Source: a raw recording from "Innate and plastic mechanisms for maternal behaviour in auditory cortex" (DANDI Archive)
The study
Mouse pups away from the nest emit ultrasonic distress calls, and virgin females can come to retrieve them while co-housed with a mother and litter. The authors imaged calcium in excitatory or inhibitory neurons of female auditory cortex during pure tones, pup calls and altered calls, to ask how much sensitivity to calls is innate and how experience and oxytocin shape it.

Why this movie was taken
This virgin (C57BL/6) was co-housed, tested for retrieval every 12 hours, and imaged in vivo at baseline, first retrieval and 24 hours later. This is the first-retrieval stage. Pitch-shifted versions of a pup call were played (the session name suggests call 61f, listed as prototypical, and shifts of 3, 6 and 9 semitones; our reading); sound times are not stored. One grey two-photon panel shows a calcium indicator (type not recorded) in inhibitory neurons; brighter means more calcium, which rises with firing. The clip is 232 frames over 59.14 s, about 3.9 frames per second, from raw frames 323-556 of 980. Three-frame running mean (0.8 s), slight smoothing, fixed contrast, 1.5-fold enlargement; no motion or bleaching correction. Scale and depth are not recorded; orientation may be rotated or mirrored. Responses cannot be tied to individual sounds.

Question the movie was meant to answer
Do inhibitory neurons in auditory cortex change their calcium signal while pitch-shifted pup calls are played, and if so which cells, when and how strongly?

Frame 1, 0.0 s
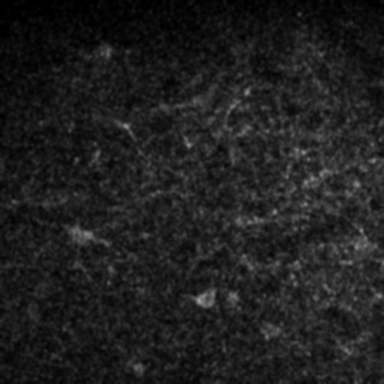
Inhibitory interneurons in this female's auditory cortex form a sparse network of cell bodies, dendrites and axons threaded among excitatory neurons that carry no signal here. In auditory cortex generally, sound-driven thalamic and local excitatory input makes interneurons fire, calcium enters through voltage-gated channels, and the GABA they release shapes how strongly, how long and how selectively neighbours respond. In other work, maternal experience and oxytocin shift the balance of inhibition and excitation evoked by pup calls. Pitch-shifted versions of one call ask how far these cells tolerate departures from it, in a virgin that has just begun retrieving.

At this moment the network looks mostly quiet. About half a dozen somata stand out dimly: a triangular cell with a dendrite leaving one corner is the brightest, with a smaller, fainter neighbour beside it, and a spindle-shaped cell tapers into a process. The triangular cell has a paler centre, probably a nucleus that excludes the indicator. Short beaded neurites cross the plane, and fine neuropil is denser on one side of the field. One frame cannot separate firing from indicator level or focal depth, so these brightnesses serve only as a baseline, and unseen cells may simply be silent.

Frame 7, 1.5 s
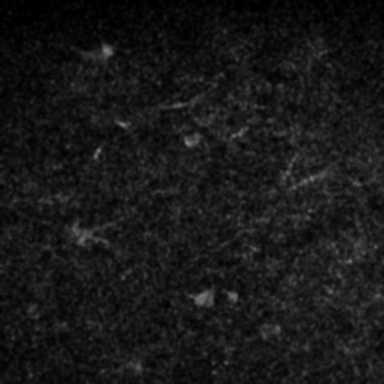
The interneurons' cell bodies give no clear sign of a calcium response here; more likely the brain moved slightly along the optical axis, so a different slice of the same network is now in view. Rising calcium would brighten a cell without changing its outline, yet the anatomy itself changes over about a second. A curved neurite and a beaded horizontal one fade, while a straight process sharpens and a small round soma with a dark centre emerges where only a short neurite lay. The triangular cell loses its dim nuclear centre, as expected if the plane left its nucleus for surrounding cytoplasm. The cell called spindle-shaped earlier now shows several branches, so it is better described as multipolar.

The denser neuropil also dims, by about a third, after being brightest near 0.3 s. The depth change could contribute, but so broad and smooth a fade also fits the end of a calcium rise in interneuron axons and dendrites that began before the clip. Breathing or body movement is a plausible cause of the shift. The first frame is therefore a poor baseline, for cells that have changed depth and for the neuropil.

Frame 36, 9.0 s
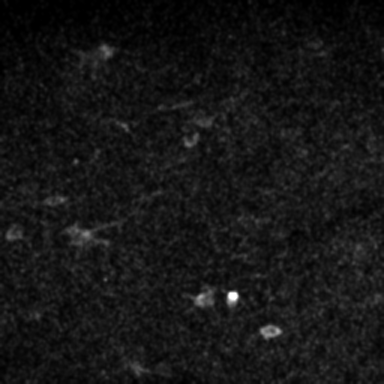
Interneurons now produce two separate calcium responses, each probably a burst of spikes that opens voltage-gated calcium channels. The first, from about 3.3 s, is in a branched soma near the edge of the field, away from the denser neuropil. It brightens nearly threefold by 5.9 s along with its dendrites, keeps its outline, and fades over about three seconds, too slowly for a passing focus change. Fine processes on that side and a long, thin neurite beyond the multipolar cell also brighten at about 4–6 s but are gone by 6.5 s, well before that soma has faded. The oval soma disappears when they are clearest, so the plane probably moved as well.

The second response comes between about 8.2 and 9.0 s. The small soma beside the triangular cell roughly triples in place, its outline little changed, which a depth shift alone would not readily explain. An oval neighbour also brightens sharply around a dark nucleus, and two somata near the multipolar cell become distinct, though refocusing may contribute there. The triangular cell rises only modestly and other labelled cells hardly do, so recruitment is selective and the two responses involve different cells. A shared sound or a change in arousal could drive either; the call playing is unknown.

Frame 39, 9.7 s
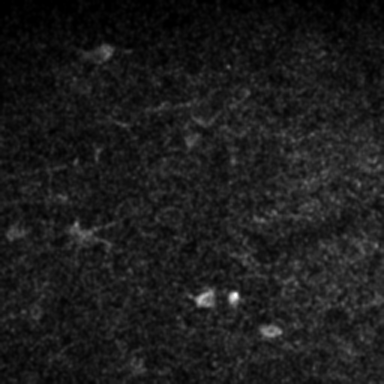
Interneuron axons and dendrites on the denser side are probably beginning a shared calcium rise as the small soma beside the triangular cell passes the peak of its own response. Neuropil there brightens by about three quarters between 9.2 and 9.7 s, mostly in the last quarter-second. The oval cell keeps its ring around a dark nucleus meanwhile, so the plane has not simply left the cell bodies. Many processes becoming active together would give so broad and quick a gain.

The small soma holds through 9.2 s, then dims and loses its compact round outline by 9.7 s. Falling calcium, as pumps and exchangers clear it once spiking slows, would do this, but the imaging plane is also moving and may account for part of the drop. The oval neighbour fades only a little, so the two cells need not share a time course. The triangular cell brightens while its dim nuclear centre returns; that could be a delayed calcium rise or a cut through its nucleus.

Elsewhere the spindle-like soma near the multipolar cell disappears and a V-shaped neurite emerges, so a depth shift does accompany the neuropil's rise and probably adds to it.

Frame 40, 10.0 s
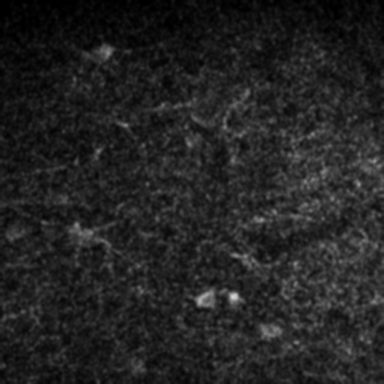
The interneurons' fine processes now probably carry a broad calcium rise, while a depth shift takes the plane off some of the responding somata. Neuropil on the denser side has more than doubled since 9.2 s, on the same side that was bright when the movie opened, and it brightens diffusely around an unlabelled dark gap, possibly a blood vessel. The gap stays in place, which argues against a large sideways shift. Synchronous calcium entry into axons and dendrites would explain so fast and widespread a gain.

The shift is real too. The oval cell dims and its dark nucleus blurs within about 0.3 s, and calcium clearance alone should fade a soma without dissolving its outline. A branched neurite sharpens beside the gap, and more of the multipolar cell's dendrite comes into view, so newly exposed processes add to the neuropil's gain. The small soma beside the triangular cell dims further and the triangular cell falls slightly, so the triangular cell's recent brightening has not yet built into a clear response. Frame averaging blurs the timing of so short a change.

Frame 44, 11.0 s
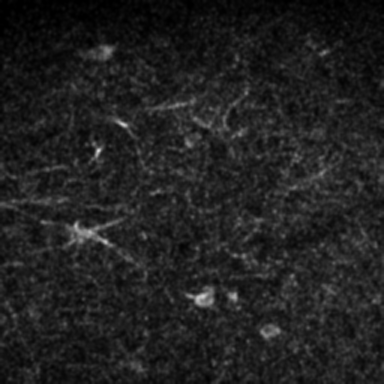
The neuropil's calcium rise passes its peak here, and the brain swings out of the plane and partly back, while the multipolar interneuron starts to brighten. Neuropil on the denser side is brightest at 10.2 s, nearly three times its level a second before, and has lost more than half of that gain by 11.0 s. A synchronous calcium entry into axons and dendrites followed by clearance fits this quick rise and fall, though newly exposed processes probably add to it.

The depth swing is clear in the somata. The triangular cell fades until about 10.5 s while the oval cell stays blurred. By 11.0 s both are sharp again, each with a dim nuclear centre and the triangular cell with its corner dendrite. Calcium clearance could not restore a soma's outline so quickly.

The small soma does not recover with them. It remains dim about two seconds after its peak, so its calcium has probably fallen as spiking slowed, though its own depth is uncertain.

The multipolar cell shows long radiating dendrites. Entering focus probably explains their appearance, but its soma has brightened steadily since 9.7 s, so calcium may be rising there too.

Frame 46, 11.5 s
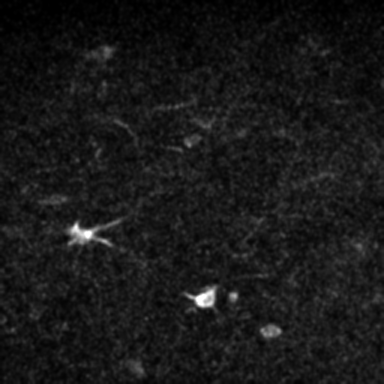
The triangular and multipolar interneurons are now probably firing together, about a second after the neuropil's calcium rise. In the half second to 11.5 s each gains well over half again in brightness and parts of both saturate the display, while the oval cell hardly changes. The triangular cell's nucleus stays dimmer than its cytoplasm, which favours calcium entering with spikes over a cut through thicker cytoplasm. A bright spot develops in the multipolar soma as well.

Refocusing accompanies this. Between 11.0 and 11.5 s the spindle-like soma near the multipolar cell re-forms, while neuropil returns to its earlier level and fine neurites fade across the field. The multipolar cell's long dendrites shrink to proximal stubs as its soma brightens, which supports the earlier view that those dendrites had mainly come into focus. A slow decay at a steady depth would further favour firing.

The small soma beside the triangular cell regains its round outline but stays only modestly bright, which strengthens the case that its calcium really fell after its peak, and that it is not part of this response.

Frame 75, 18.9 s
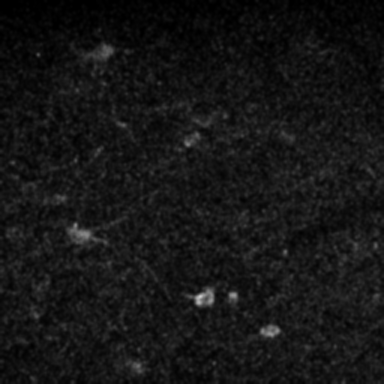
The triangular and multipolar interneurons were probably firing near 11.5 s, and their calcium is cleared before a second, briefer burst near 18 s. Both dim sharply by 12.8 s and more slowly to about 13.6 s, then stay low until about 17 s, as expected when spiking stops and pumps and exchangers remove calcium. Their cell bodies and main processes stay in place, which favours falling calcium over loss of the plane. Some fine neurites also fade, so a small depth change may contribute.

The oval cell follows a different course. From about 14 s it brightens, roughly doubling by 16.4–17.4 s while the triangular and multipolar cells are low. The small soma rises only a little at first. It then climbs quickly from 17.1 s to a peak near 18.0 s, and the triangular cell follows to a peak near 18.4 s, both nearly doubling, while the multipolar soma gains less and the oval cell is already easing. All have fallen by 18.9 s.

The triangular cell and its small neighbour thus respond together here, although they did not near 11.5 s. Outlines hold steady through the burst, so calcium is the likelier cause. Inhibition seems recruited in changing subsets rather than network-wide, and none of these rises can be assigned to a call.

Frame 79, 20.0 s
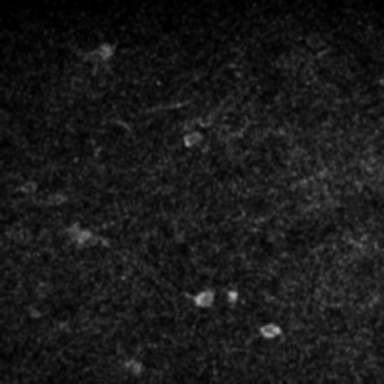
Interneuron axons and dendrites on the denser side are probably starting another shared calcium rise, about ten seconds after the last, joined by the small soma and the oval cell, although the plane is also drifting. The drift comes first and is slow: between 18.9 and 19.7 s the multipolar cell loses its dendrites and blurs, while a ring-like soma near it emerges and a straight neurite farther away begins to sharpen. The triangular cell also loses its distinct nuclear centre and dims by a further fifth to 19.4 s, as the last of its brief burst is cleared and the cut through it changes.

The neuropil gain is faster, mostly within the last 0.3 s, and spreads diffusely on both sides of the dark gap. The small soma and oval cell brighten modestly with it, and the oval cell keeps a sharp rim around its nucleus. Around 10 s, similar neuropil brightening accompanied that cell's blurring, so loss of its plane cannot be the whole explanation now. Common input is plausible, but newly exposed processes could still contribute; whether the rise persists will help decide.

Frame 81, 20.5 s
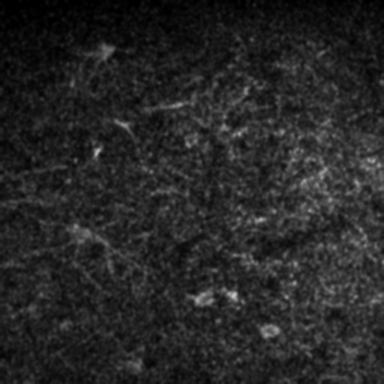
The shared calcium rise in interneuron processes is now well under way, and a depth excursion accompanies it. Neuropil on the denser side has reached about 2.6 times its level at 19.4 s, resolving into beads and short filaments around the dark gap. The gain is spread over the field much as it was near 10.3 s, some ten seconds earlier, and the opening frames caught the end of a similar one about ten seconds before that. So regular a return points to a timed drive, perhaps the played sounds, reaching many axons and dendrites together.

The plane moves too. The multipolar cell shows long radiating dendrites, distant neurites sharpen, the small soma gives way to bright beads, and a rounded soma near the straight neurite breaks up. Focus therefore adds to what is seen. Yet the oval cell keeps its brightness and a blurred ring, and the multipolar soma holds its own level while its surroundings brighten, so the plane has not simply left the cell bodies.

In other work, sounds evoke small, stereotyped body movements in head-fixed mice (PMC9905016), so a call could both drive the neuropil and shift the brain.

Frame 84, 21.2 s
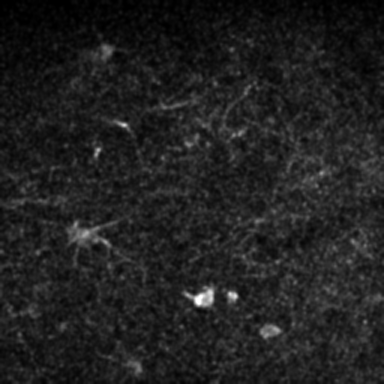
The triangular interneuron is probably starting to fire as the neuropil's calcium rise fades and the brain swings back from its depth excursion. The cell nearly doubles in brightness between 20.7 and 21.2 s, far more than the oval cell, which hardly changes. The multipolar soma gains modestly while its long lower dendrites shorten and another sharpens, so refocusing may suffice there. The small soma regains its compact outline.

Neuropil on the denser side holds to about 20.7 s, then loses about half its gain within half a second. Different thin, curved fibres replace some of its beads beside the dark gap. Clearance would dim the same fibres rather than exchange them, so depth contributes to the fade, but the gain is falling across the whole denser side, as it would after a synchronous calcium rise.

The order repeats that near 10–11.5 s: neuropil first, then the triangular soma about a second later. A shared drive that reaches fine processes and then recruits particular somata would produce this, and so could movement-linked arousal. A matching cut through thicker cytoplasm remains possible; a slow decay at steady depth would favour spikes.

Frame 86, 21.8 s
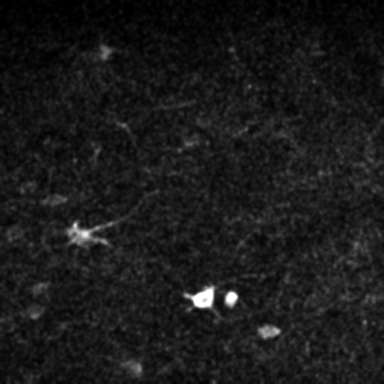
The triangular interneuron and its small neighbour are now probably firing strongly together, while the brain finishes returning to the depth of the cell bodies. The triangular cell makes most of its gain by 21.5 s; the small soma rises more gradually and reaches full display brightness by 21.8 s, though averaging blurs that lag. A dark nuclear spot stays visible inside the triangular cell as its cytoplasm brightens. A cut through thicker cytoplasm should hide the nucleus, so calcium entry now looks the better explanation. The small soma also becomes larger and rounder, so refocusing probably adds to its gain.

Refocusing is clear elsewhere: the spindle-like soma re-forms, faint somata appear nearby, and fibres around the dark gap fade. The multipolar soma brightens moderately as a longer dendrite comes into view, and the oval cell gains little. The triangular cell and small soma also rose together near 18 s, but near 11.5 s the triangular cell rose without it, so their pairing is not fixed; shared sound-driven or arousal-related input may join them on some occasions.

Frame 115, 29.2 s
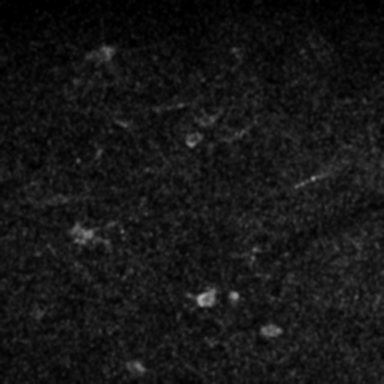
The strongest and broadest interneuron response so far peaks and is then cleared. By 23.0 s the multipolar cell has joined the triangular cell and its small neighbour, and its soma and dendrites brighten together, unlike during the 20.5 s excursion, when its dendrites appeared without a brighter soma. Spikes invading its dendrites would do this, so refocusing no longer suffices for its gain. The spindle-like soma and another soma beyond the multipolar cell also brighten several-fold, while the oval cell changes only modestly, so recruitment remains uneven.

The cells then part company. The spindle-like soma and its companion peak near 23.2 s and fade within about two seconds. The triangular cell stays high to about 25 s, though display saturation hides the true peaks, then falls over the next two to three seconds; the small soma and multipolar cell turn down slightly sooner. The triangular cell keeps its place and its dim nuclear centre returns. This is the slow decay that earlier notes said would favour firing, and it probably reflects slowing spikes followed by calcium clearance. Shared sound-driven input or arousal could have recruited these cells.

From about 26.6 s the plane probably drifts as well: a ring-like soma emerges, then a distant straight neurite sharpens, as near 19 s. The last part of the dimming is therefore less certain.

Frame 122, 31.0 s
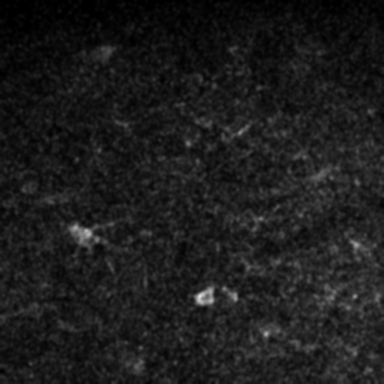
The triangular interneuron probably fires briefly near 30 s, as the brain begins another depth excursion that carries the plane off several somata and into their processes. The triangular cell nearly doubles between 28.9 and 29.9 s while its nucleus stays dark and its corner dendrite stays visible, which favours calcium entry; the gain has largely gone by 30.7 s. The multipolar soma rises by about half to 30.4 s. The triangular cell then loses its corner dendrite and the multipolar cell gains a longer one, so a changed cut affects what follows.

The excursion is slow until 29.7 s, then quicker. The oval cell goes from a filled oval to a ring around its nucleus by 30.2 s, then breaks up. The small soma gives way to a bent process, probably its edge and a proximal dendrite. The ring-like soma fades and the straight neurite blurs. Falling calcium would dim these cells without reshaping them.

Neuropil on the denser side brightens from about 30.4 s, again about ten seconds after the last rise, but only by about 45%, far less than near 10 and 20 s. It starts after the oval cell begins to change, so newly exposed axons and dendrites may explain much of it, with a weaker repeat of the timed calcium rise possibly adding to it.

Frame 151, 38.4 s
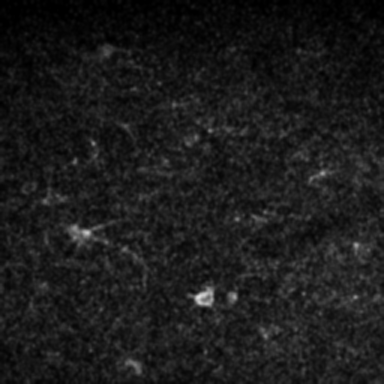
The brain probably moves through a larger, longer depth change here, and the interneurons show no broad calcium response as it recovers. A brief partial return by 32.3 s restores the small soma. By 33.0–33.5 s that soma vanishes, the triangular cell shrinks to a dim wedge, the oval cell is lost, and the multipolar cell is left as a soma with few processes. A long, branched neurite crosses the plane at about 33 s, fades by 34 s and returns at about 35 s, each time briefly. Falling calcium would not exchange structures this way.

A different soma comes into view at the far edge of the denser side, well away from the oval cell. It strengthens from 31.5 s, shows a bright, complete ring near 33.5 s, then dims by 35.8 s. Firing could contribute, but a better cut around its nucleus may suffice.

From 35.8 s the triangular cell and small soma re-form, and both brighten by 38.4 s, the triangular cell by about three quarters, as the multipolar dendrites return. This is weaker than after 21 s, so movement does not reliably bring strong firing, although brief responses could have been missed while the somata were out of plane.

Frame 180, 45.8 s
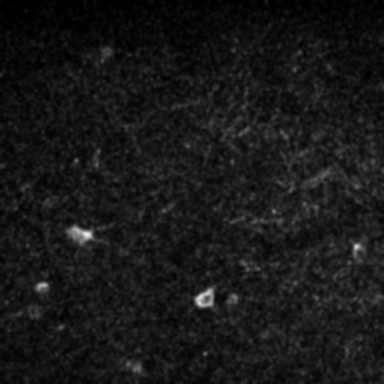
The triangular interneuron probably fires twice here, near 39 and 41.7 s, with different partners. By 39.1 s it has brightened by nearly half again around its dark nucleus, and the spindle-like soma more than triples with it, while the multipolar soma climbs slowly and the small soma stays dim. Both triangular and spindle-like cells are falling by 40.4 s.

Neuropil on the denser side then doubles, peaking near 41.0 s with the triangular outline and nucleus unchanged, so calcium in axons and dendrites is the likelier cause. Within a second the triangular and multipolar somata peak, near 41.7 and 42.0 s. This repeats the neuropil-then-soma order seen near 10 and 20 s. The multipolar cell loses its gain within about a second, the triangular cell over about two. The small soma again stays out, as near 11.5 s. A soma below the multipolar cell and the one at the far edge also strengthen from 41–42 s and persist, suggesting lasting drift or calcium.

Neuropil peaks near 0.3, 10.3, 20.7, about 31 and 41.0 s are thus spaced by 10–10.5 s. In another female given this protocol, neuropil brightens at the same interval, which favours the sound sequence over a private body rhythm. A smaller rise at 44.5 s, as the triangular cell dims and blurs, is off that beat and probably another depth excursion.

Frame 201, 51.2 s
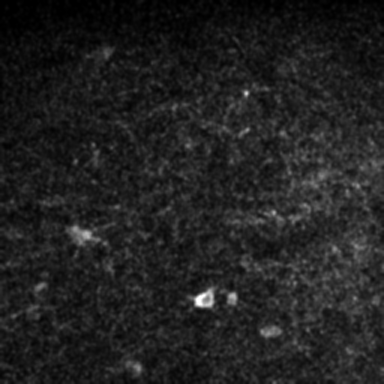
The triangular interneuron and its small neighbour probably fire strongly together again from about 47 s, then their calcium falls at different rates. Both are dim at 46.6 s. By 47.6 s the small soma saturates the display, and the triangular cell has doubled around its still-dark nucleus, which favours calcium entry. The small soma then declines from about 48 s, while the triangular cell stays high to 50.2 s, perhaps because it keeps spiking. The multipolar soma changes only modestly. An oval soma near the pair, probably the oval cell, appears by 47.6 s, but a ring-like soma at the far edge of the denser side fades then, so depth may explain both.

From about 50.5 s neuropil on the denser side doubles to 51.2 s, ten seconds after the last such rise and with the same spread across the field. The triangular and small cells dim but keep their outlines, the triangular cell its dark nucleus, so the plane has moved little and a synchronous calcium rise in axons and dendrites is the better explanation. The regular return strengthens the case for a timed drive, most plausibly the played sounds. The pair, however, fired about six seconds after the 41 s rise, between beats, so its strongest bursts are not all tied to that drive at a fixed delay.

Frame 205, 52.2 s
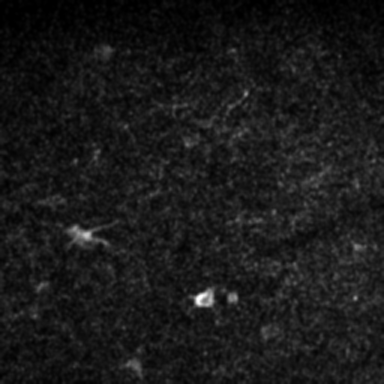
Calcium in the interneurons' fine processes is probably being cleared after its latest shared rise, while the triangular interneuron stays raised without a clear new burst. Neuropil on the denser side peaks near 51.4 s, then loses about two thirds of its gain on both sides of the dark gap by 52.2 s, much as it faded after the rises near 10 and 20 s. A small return of the plane adds to the change: the multipolar soma regains definition, its dendrites extend again, and farther away a bright punctum resolves into the end of an oblique neurite.

Unlike near 11.5, 21.5 and 42 s, no soma builds a strong response about a second after the neuropil. The triangular cell keeps its bright cytoplasm around a dark nucleus, holding roughly level, so some spiking may continue from its earlier response. The small soma dims by 51.7 s, then holds, its outline still compact, which fits its faster decline after that response. The oval cell fades and blurs, so the plane may have settled at a slightly different depth, perhaps alongside falling calcium.

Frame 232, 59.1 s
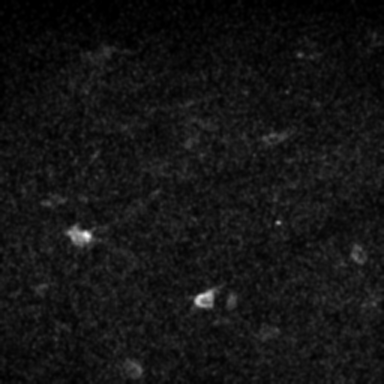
The triangular and multipolar interneurons probably fire together once more, peaking near 57.7 s after a quieter interval. First the triangular cell's raised calcium falls by 53.3 s, as if its spiking had slowed; the multipolar cell also blurs, so depth contributes. By 55.8 s the triangular cell partly brightens again and the oval cell becomes distinct, but the triangular gain has eased by 56.8 s.

Between 56.8 and 57.6 s the triangular cell doubles, its cytoplasm saturating around a dark nucleus, and the multipolar soma and dendrites brighten together, favouring spike-driven calcium entry. The spindle-like soma joins them and the small soma gains by about three quarters, so recruitment resembles the broad response near 23 s, though sharper fine neurites suggest that focus helps. Neuropil on the denser side barely changes, so this burst comes between the ten-second neuropil rises, about six seconds after the last, as the pair's burst near 47 s did.

By 59.1 s the signal has dropped. Calcium clearance probably contributes, but the multipolar dendrites vanish while its soma keeps a bright spot, the small soma changes shape and ring-like somata sharpen on the denser side, so the plane has moved too. Arousal, ongoing activity or a delayed effect of sound could recruit this group; the movie cannot say which.

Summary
Inhibitory interneurons in auditory cortex generally convert thalamic and local excitation into GABA release that restrains and sharpens neighbouring responses; here calcium stands in for their firing. Two patterns appear. First, fine axons and dendrites on the denser side brighten together for about a second near 0.3, 10.3, 20.7, 41.0 and 51.4 s, two- to threefold at the clearest, and weakly near 31 s. Second, somata respond in shifting subsets: a branched edge cell near 5.9 s; a small soma and the oval cell near 9 s; triangular and multipolar cells near 11.5 s; small and triangular cells near 18 s; the broadest group from 21 s, high to about 25 s and cleared over two to three seconds; triangular and spindle-like cells near 39 s; triangular and multipolar near 42 s; triangular and small from 47 s; and a broader group near 57.7 s.

The brain also moves in depth repeatedly, exchanging somata for processes most clearly near 10.5, 20.6 and 31–37 s. It accompanies several neuropil rises, but hardly the one at 51 s. Fine processes are sparser by 59.1 s while the triangular and multipolar somata are bright, so lasting drift probably adds to the excursions.

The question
The movie answers this partly. Inhibitory neurons do change their calcium during playback. The neuropil rises recur every 10.2 s, spread over the field the same way each time, and recur at the same interval and frame phase in another female given this protocol, so they are probably locked to the sound sequence. Strong triangular and multipolar responses follow about a second after three of the five rises that began within the clip (10, 20 and 41 s), with a brief triangular rise around the weak one near 30 s and none after 51 s. The strongest evidence is 21–27 s, where the triangular nucleus is still dark as its cytoplasm brightens, multipolar soma and dendrites brighten together, and the signal decays slowly. Other strong bursts, near 9, 18, 39, 47 and 57.7 s, fall between beats. Strength is only relative, because peaks saturate the display, depth shifts alter brightness and no steady baseline exists. Sound times are missing, so neither the cause of a given response nor the pitch shift that mattered can be settled.

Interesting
First, the ten-second neuropil rhythm. The spacing is fairly certain and a sound link is probable, but a recording of this mouse under the same protocol, in another field, shows no clear rhythm. Sounds also evoke small, stereotyped body movements in head-fixed mice (PMC9905016), so a call may both drive the neuropil and shift the brain. Playback times, body video and a calcium-independent label would separate these.

Second, the small soma joins the triangular cell near 18, 22 and 47.6 s but not near 11.5, 39 or 42 s, and declines earlier after 47.6 s. They may be different interneuron classes, or share only some inputs. The changing pairing is fairly certain, the cause is not. Volumetric imaging with post hoc typing for parvalbumin, somatostatin and VIP would test this.

Third, the multipolar soma shows an off-centre bright spot at 11.5, 38.4 and 59.1 s. It could be an overlapping second cell, thick cytoplasm, or indicator accumulation; I favour none strongly. A high-resolution depth stack and spot-versus-soma time courses would separate these.

